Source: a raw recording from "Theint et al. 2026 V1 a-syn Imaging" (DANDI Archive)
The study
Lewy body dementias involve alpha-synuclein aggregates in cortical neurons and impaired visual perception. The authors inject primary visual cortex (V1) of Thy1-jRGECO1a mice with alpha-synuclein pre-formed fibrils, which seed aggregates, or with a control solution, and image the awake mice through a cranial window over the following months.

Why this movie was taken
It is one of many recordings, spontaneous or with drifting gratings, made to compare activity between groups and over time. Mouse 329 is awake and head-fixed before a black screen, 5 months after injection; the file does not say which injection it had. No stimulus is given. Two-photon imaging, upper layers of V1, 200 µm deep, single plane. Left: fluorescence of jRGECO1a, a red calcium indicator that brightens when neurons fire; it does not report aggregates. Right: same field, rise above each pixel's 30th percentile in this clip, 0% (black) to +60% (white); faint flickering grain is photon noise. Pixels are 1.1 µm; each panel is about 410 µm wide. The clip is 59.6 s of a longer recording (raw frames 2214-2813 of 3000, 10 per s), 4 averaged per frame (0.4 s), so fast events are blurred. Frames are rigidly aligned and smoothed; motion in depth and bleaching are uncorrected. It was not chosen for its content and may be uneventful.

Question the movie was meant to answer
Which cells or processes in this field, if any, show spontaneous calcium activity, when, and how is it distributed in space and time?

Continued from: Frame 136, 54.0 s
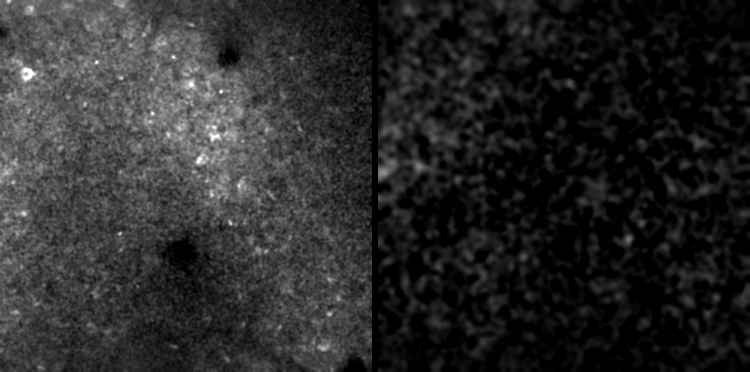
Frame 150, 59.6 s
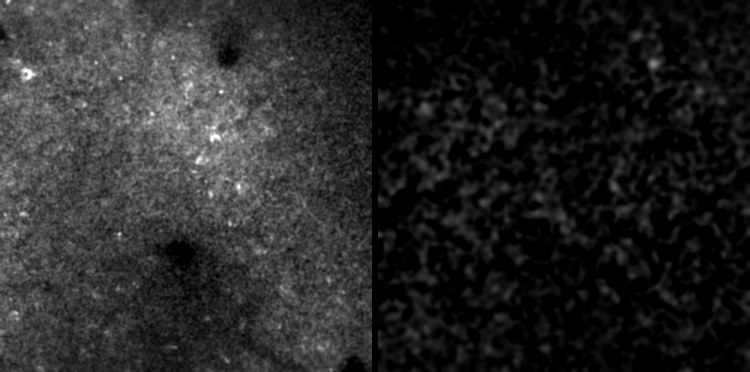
The network passes through one more diffuse rise and ends quiet, with a few neurons taking turns. At 54.8 s isolated sources stand out in dim neuropil. By 55.6 to 56.0 s neuropil brightens over most of the field, with part of the central cluster active at 55.6 s and one source below it at 56.0 s. At 56.4 s a soma about 90 µm from the brightest ring-shaped cell, one below the cluster and one at the lower edge are up together.

By 56.8 s the signal is strongest on that ring's side. A small ring-shaped cell touching the brightest ring and a soma about 33 µm away brighten strongly, with an elongated source nearer the upper vessel. The brightest ring keeps its position, and this neighbour lies on the opposite side from the one active at 44.8 s, so two separate adjacent neurons have fired. At 57.2 s neuropil is still about 7% up on the ring's side but well below its usual level beyond the central vessel, so input is regional rather than global.

After a weak field-wide rebound at 57.6 s, a soma among the bright cells between the upper vessel and the cluster fires at 58.0 s, as does the 44.8 s neighbour. By 58.8 s the ring's side is darkest. At 59.6 s a soma about 55 µm beyond the upper vessel rises modestly; the vessel shadow is unchanged. Over the clip, activity is sparse, scattered and brief, and several neurons fire repeatedly.

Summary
Layer 2/3 pyramidal neurons excite one another locally and receive thalamic and arousal-related input. Their spikes admit calcium, which jRGECO1a reports until pumps and buffers clear it; in this mouse line the signal halves in about 0.1 to 0.2 s (PMC6181368). Without a visual stimulus, small, changing sets of neurons brightened, mostly within one 0.4 s average and sometimes for 1 to 2 s. Several fired repeatedly, above all the lower cluster cell at 9.6, 13.6 and 41.2 to 41.6 s, whose soma and process filled together. At irregular intervals neuropil signal rose by about 5 to 11% over most of the field, as at 4.0, 16.8, 18.8, 27.2, 33.6, 40.8, 52.0 and 56.0 s. A few somata joined most of these rises, at least nine sources at 33.6 s, but none stood out at 18.8 s, so shared input may sometimes stay below threshold for local cells. Lulls of about 6 to 11% came at 9.2, 13.2, 28.4, 32.8, 36.8 and 42.8 s, several within 0.4 s. Cell outlines and pinpoint bright spots did not change with them, so movement in depth is not their main cause. The network ended quiet at 59.6 s, with no clear progressive change.

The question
The movie largely answers it. Scattered somata, a few compact sources and broad neuropil patches show brief spontaneous activity, without a travelling wave or whole-population burst. The clearest firing is in the lower cluster cell; the soma about 60 µm from the cluster (14.4, 22.0, 30.4 and weakly 50.8 s); the ring-shaped neuron at 0.8 to 2.0 and 7.6 s; the site at 21.6 and 26.0 to 26.4 s; the soma at 10.0, 34.0 to 35.6 and 43.6 s; the soma at 33.6 s; and the compact source at 48.0 to 50.0 and 51.6 to 52.8 s. Neuropil activity is field-wide (4.0, 33.6, 56.0 s) or regional, most sustained on the brightest ring's side at 46.0 to 47.6 s. Weak single-average spots remain uncertain, and shifts of a micrometre or two in depth cannot be excluded. One clip with unknown injection cannot show an alpha-synuclein effect.

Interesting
1. Neuropil rises and collapses almost field-wide within 0.4 s (32.8 to 33.2 s, about 15%; 42.4 to 42.8 s, about 12%). Pinpoint bright spots keep their contrast while neuropil differs by about 12% between dark and bright periods. A change in illumination or blood absorption would scale both, and refocusing would blur the spots. In other V1 recordings, neuropil fluctuations are coherent over at least 200 µm (PMC5519560). Confidence in a neural origin is moderate to high; that arousal drives it is a guess. Test with pupil and running records and a calcium-insensitive marker.

2. Some neurons recur together: two somata on the brightest ring's side at 10.0, 34.0 and 34.8 s, and the pair 75 µm apart at 16.8, 33.6 and 40.0 s. Co-activation across the field exceeds chance when each source's timing is shuffled. Shared input alone could produce it; layer 2/3 of V1 is known to hold spontaneous ensembles (PMC8376248). Confidence is moderate for co-activation, low for fixed ensembles. Test in longer recordings.

3. The brightest ring-shaped cell stays bright without a clear transient while two adjacent cells fire (44.8 and 56.8 s). High indicator level, indicator stored in lysosomes, raised resting calcium or autofluorescence could explain it. Confidence in the observation is high; the cause is unknown. Test with spectral or lifetime imaging, then stain the same cell for phosphorylated alpha-synuclein.

